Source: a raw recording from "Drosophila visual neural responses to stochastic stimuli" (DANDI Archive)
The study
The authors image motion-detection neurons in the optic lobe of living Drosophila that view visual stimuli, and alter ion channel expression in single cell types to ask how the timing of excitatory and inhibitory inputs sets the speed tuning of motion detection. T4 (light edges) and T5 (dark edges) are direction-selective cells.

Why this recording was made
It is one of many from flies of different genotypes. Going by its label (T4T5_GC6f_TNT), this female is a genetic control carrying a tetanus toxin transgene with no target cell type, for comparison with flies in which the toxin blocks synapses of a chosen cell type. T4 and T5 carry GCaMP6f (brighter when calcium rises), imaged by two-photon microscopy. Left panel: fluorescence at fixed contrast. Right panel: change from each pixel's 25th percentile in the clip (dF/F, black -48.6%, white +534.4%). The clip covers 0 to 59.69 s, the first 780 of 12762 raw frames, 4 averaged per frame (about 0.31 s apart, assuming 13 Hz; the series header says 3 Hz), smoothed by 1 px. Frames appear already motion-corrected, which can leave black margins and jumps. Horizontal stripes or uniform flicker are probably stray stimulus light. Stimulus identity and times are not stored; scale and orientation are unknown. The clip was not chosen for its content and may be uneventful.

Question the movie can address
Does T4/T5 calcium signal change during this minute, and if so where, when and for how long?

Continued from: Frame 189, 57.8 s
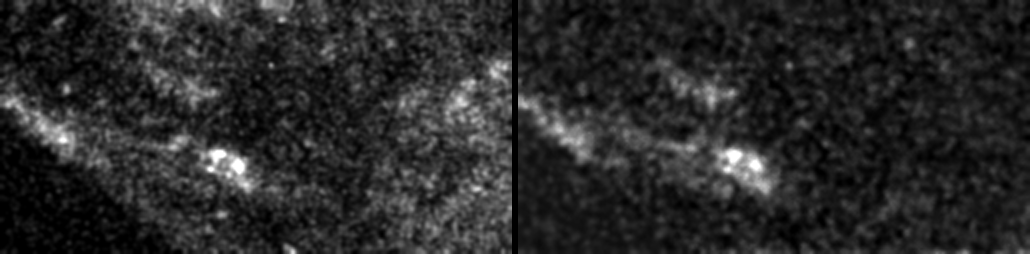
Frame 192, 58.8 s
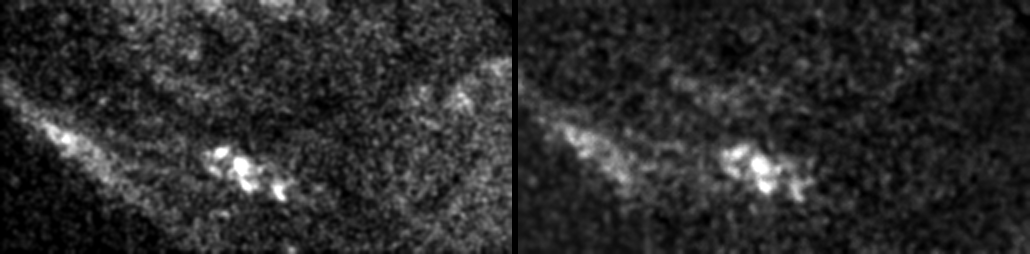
T4/T5 activity is again travelling along the tissue, recruiting new processes ahead while those behind clear calcium. The hot patch enlarges by 58.2 s as its far spot stretches forward, then resolves into separate bright clumps at 58.5 s. A small group beyond it, barely raised at 58.2 s, becomes clear at 58.5 s and strengthens by 58.8 s while the rearmost spot dims. Along the border, the core peaks at 58.2 s; activity then extends in the same direction and the trailing end falls. Thin strands leading to the hot patch rise briefly at 58.2 s and fade, and the deeper strip breaks up and nearly vanishes.

This repeats the first episode's order and direction about 49 s later, even down to the far-end group. Neighbouring retinotopic columns were therefore probably driven in the same sequence by a similar moving feature. It strengthens the idea of alternating stimuli, since the second episode shifted the opposite way. Clumps that stay in place while others appear argue against tissue drift.

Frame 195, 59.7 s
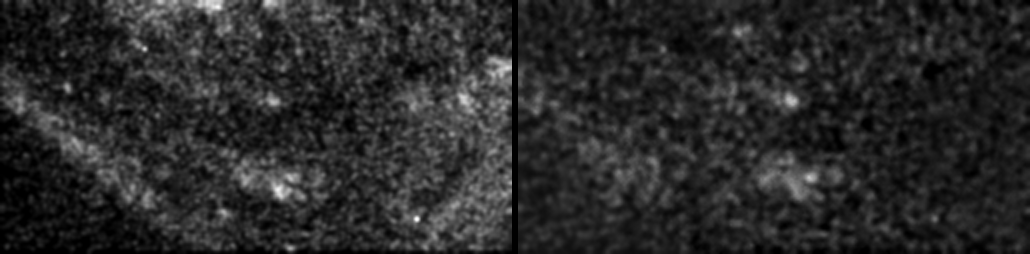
T4/T5 processes are now clearing calcium from behind while the last of the drive reaches processes farther along. In the hot patch, the rear spots lose dF/F first. By 59.4 s the far-end group is brightest, and by 59.7 s only a modest glow and one small spot remain there. The border strip's activity still reaches farther along at 59.1 s, then sinks close to the grain. Deeper in, a small group appears at 59.1 s beyond the vanished strip, becomes compact by 59.4 s and narrows to one spot.

A late, compact deeper group also closed the first episode. It now looks more like later columns of the same deeper zone than a separate late layer, as suggested at 10.8 s. All three zones therefore probably follow one feature crossing the retinotopic map.

Tissue sharpening near the opposite margin suggests a slight focus shift, which may exaggerate the final drop. The clip ends before full recovery, so this third episode's duration is unknown.

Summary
T4 and T5 neurons compare excitatory and inhibitory inputs from neighbouring points in space. When motion in their preferred direction depolarises them, calcium enters their processes, which GCaMP6f reports. In this control fly, whose synapses should work normally, the processes rested near baseline for most of the minute and responded strongly in three episodes.

The first began at 8.0 s in a border strip, an inward band and a deeper strip, possibly separate lobula plate layers. Activity swept along all three, was strong at 9.8 s, fell sharply by 11.4 s, and was followed by a weak second rise at about 12.3 to 14.5 s. The second, from 32.9 s, came as two pulses: a moderate one in the same direction, near 34 to 35 s, then a stronger one running back the opposite way, peaking at 36.6 to 36.9 s and clearing by about 39 s. The third began at 56.9 s, repeated the first sweep and was still fading at 59.7 s. Between episodes, small patches elsewhere responded briefly and weakly.

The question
Yes: T4/T5 calcium changed strongly in the same three zones at about 8.0 to 14.5 s (weakly after 12 s), 32.9 to 39 s and from 56.9 s to the clip's end. The frames at 9.8, 33.8 and 59.7 s show localised rises in both fluorescence and dF/F, against rest at 0.0 and 46.2 s. A slow brightening of the unlabelled corner, probably stray display light, lifts dF/F everywhere from about 8 to 25 s and 33 to 50 s, but it is diffuse and cannot make these strips.

Smaller responses occurred near 0.9, 22 to 24, 26 to 27, 30 to 31, 48.6, 50.5 and 53 s. Several recur at the same sites about 25 or 50 s apart, and the flank holds its position, so most are probably real. The third episode's end is missing. Without stimulus records, and with only this fly here, the movie cannot show speed tuning or any toxin effect.

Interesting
1. The first and third episodes swept in the same order, about 49 s apart, while the second ran forward and then back. The 0.9 s patches likewise reappear at 50.5 s. The order is well measured; a moving feature crossing the retinotopic map in changing directions is a guess. Because the same zones answer both orders, they cannot be assigned to opposite preferred directions. Aligning the full recording to stimulus logs and mapping receptive fields would test this.

2. Strong episodes start as stray light begins to rise, and weak ones cluster as it falls, with silence while it is steady. Another control fly's recording shows the same slow light cycle at the same times, so it belongs to the stimulus. T4 prefers brightness increments and T5 decrements (PMC5582866), so these processes may be mainly T4 driven by light edges. Confidence is moderate for the timing and low for cell type; single-polarity edges with T4-only or T5-only labelling would decide.

3. The weak rise after the first episode dips and returns, from the far end of the band backward, like a faint version of the second episode's return pulse. It is therefore more likely renewed input than slow clearance, but it is small. Repeated identical stimuli, with voltage imaging of the same terminals, would distinguish the two.

